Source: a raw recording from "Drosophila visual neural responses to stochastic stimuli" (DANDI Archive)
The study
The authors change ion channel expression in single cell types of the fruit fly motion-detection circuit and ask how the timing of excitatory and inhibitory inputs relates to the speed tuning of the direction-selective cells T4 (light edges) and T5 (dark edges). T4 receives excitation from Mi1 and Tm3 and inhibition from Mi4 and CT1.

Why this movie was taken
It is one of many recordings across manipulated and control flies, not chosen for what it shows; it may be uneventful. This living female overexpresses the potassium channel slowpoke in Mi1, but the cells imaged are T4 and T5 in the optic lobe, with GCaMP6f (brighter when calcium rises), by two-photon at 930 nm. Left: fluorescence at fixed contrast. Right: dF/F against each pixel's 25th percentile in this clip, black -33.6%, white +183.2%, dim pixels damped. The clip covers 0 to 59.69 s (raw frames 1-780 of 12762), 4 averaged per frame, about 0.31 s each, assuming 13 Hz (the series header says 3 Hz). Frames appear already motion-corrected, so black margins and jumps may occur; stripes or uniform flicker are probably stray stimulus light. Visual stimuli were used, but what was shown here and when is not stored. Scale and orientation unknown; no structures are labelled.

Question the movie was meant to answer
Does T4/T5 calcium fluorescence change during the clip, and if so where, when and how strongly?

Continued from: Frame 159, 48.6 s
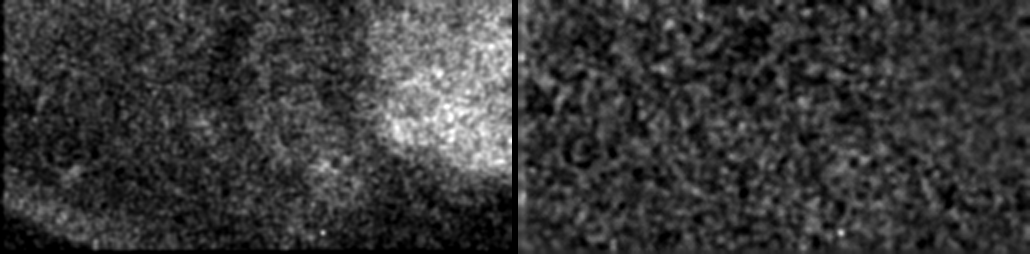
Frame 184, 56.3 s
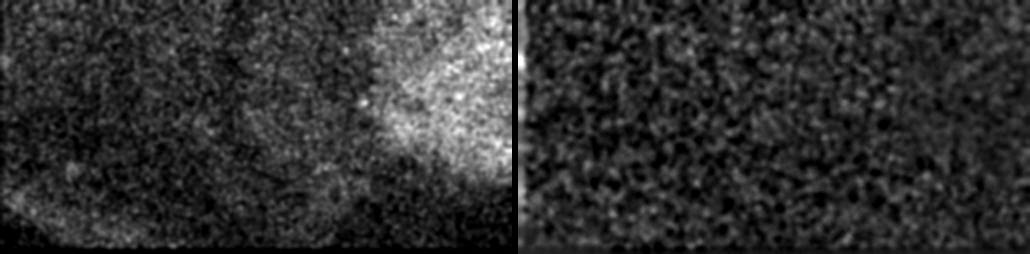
T4 and T5 stay near rest for almost eight seconds after the fourth response, with no organised calcium rise in the fainter neuropil. Slight differences there stay within the grain. This quiet fits the gaps between earlier responses and a stimulus recurring every 11 to 12 s; if that guess holds, the next response should come near 57 to 58 s.

The exception is the slow tail of the fourth response. The small structures of the leading cluster remain raised at about 25 to 40% dF/F from 49.2 to 50.8 s, fall to about 20% by 51.4 s and reach their baseline near 10% by 52.3 s, some five seconds after their peak. Neighbouring processes do not join, so this is calcium lingering, or entering at a low rate, in one small part of the circuit rather than a new response. Frame-to-frame scatter along the tail is within the grain. The pinpoint of 48.6 s does not persist; the dense territory stays flat apart from a slow dimming, probably bleaching or a little axial drift.

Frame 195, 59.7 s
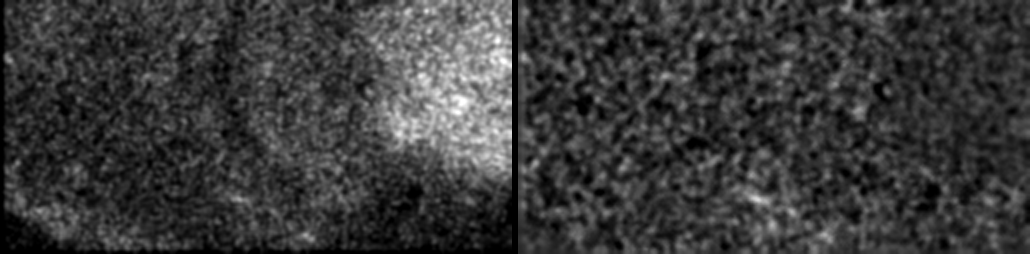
T4/T5 processes begin a fifth response, about a second later than the 57 to 58 s I predicted. They stay at baseline through 58.8 s. At 59.1 s calcium is up moderately in a compact patch at the lower margin, and at 59.4 s the same patch is much stronger, its brightest points reaching the top of the dF/F scale. By 59.7 s it has shrunk to weak points, and a streaky, elongated site farther from both the margin and the dense territory, silent at 59.4 s, is now the strongest, with both sites visible in fluorescence too. New entry ahead of fading signal suggests another sweep away from the margin, as in the first two responses and opposite to the third and fourth. The streaky site also lies on the strip used by the first sweep, which supports the same direction. Residual tissue movement is too small to explain that order.

The margin was most active near 11.1, 23.4, 35.1, 47.4 and 59.4 s, so an edge crosses it about every 12 s whichever way it travels. Onsets look uneven because an inward sweep reaches the margin last and an outward one first. The dense territory stays flat, and the clip ends mid-response.

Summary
T4 and T5 depolarise when an edge moves in their preferred direction. Calcium then enters, GCaMP6f brightens, and retinotopic order turns a moving edge into activity that passes between neighbouring columns. Here these cells stayed near rest for most of the clip, apart from one small site active twice between 0.9 and 3.4 s, and gave five brief responses. The first (11.1-13.2 s) and second (23.1-25.5 s) stepped away from the lower margin; the third (33.5-35.4 s) and fourth (45.2-48 s) advanced toward it. A fifth began at the margin at 59.1 s, moved away and was unfinished. The second and fourth clearly involved two sets of processes. Strong sites usually lit and dimmed within 0.3-0.6 s as others were recruited, and most were back at baseline within about 1-2 s, but a row of small structures nearest the dense territory took about four to five seconds. The dense territory never clearly responded.

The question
Largely answered. T4/T5 calcium clearly changes: local dF/F reaches the display limit of 183% over patches at 23.4-24.9, 34.2 and 45.8-46.8 s, and at a few points near 11-12 and 59.4 s, with matching fluorescence rises. All responses lie in the fainter neuropil. True peaks are hidden by saturation. Three of four other flies examined, including a Mi1-driver control, respond at nearly the same clip times, so a shared stimulus probably drives them; the fourth, a tetanus-toxin control label, has partly different timing. The movie cannot separate T4 from T5, say which stimulus was shown, or show what slowpoke in Mi1 does, which needs stimulus records and matched control flies.

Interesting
1. Opposite directions use neighbouring strips. Motion away from the margin lights the outer strip of the farther band, motion toward it the strip beside it, nearer the dense territory; the same arrangement appears in three other flies. T4/T5 axons sort by preferred direction into lobula plate layers, with opposite directions in adjacent layers (PMC5582866), so these are probably two such layers. The strips are fairly certain, their identity is not. Layer markers with stimulus logs would test this.

2. The set nearest the dense territory behaves differently. The same small structures respond to both directions, decay slowly, and in the fourth response lag the farther set by about 0.3 s. They might lie in a dendritic region with mixed subtypes. The responses are certain, the explanation a guess. T4-only and T5-only drivers with receptive-field mapping would help.

3. The dense territory is bright but unresponsive. It may hold cell bodies or unstimulated columns, or high resting fluorescence may mask small rises. Its flatness is fairly certain, its identity a guess. A structural stack and full-field edges in all directions would distinguish these.

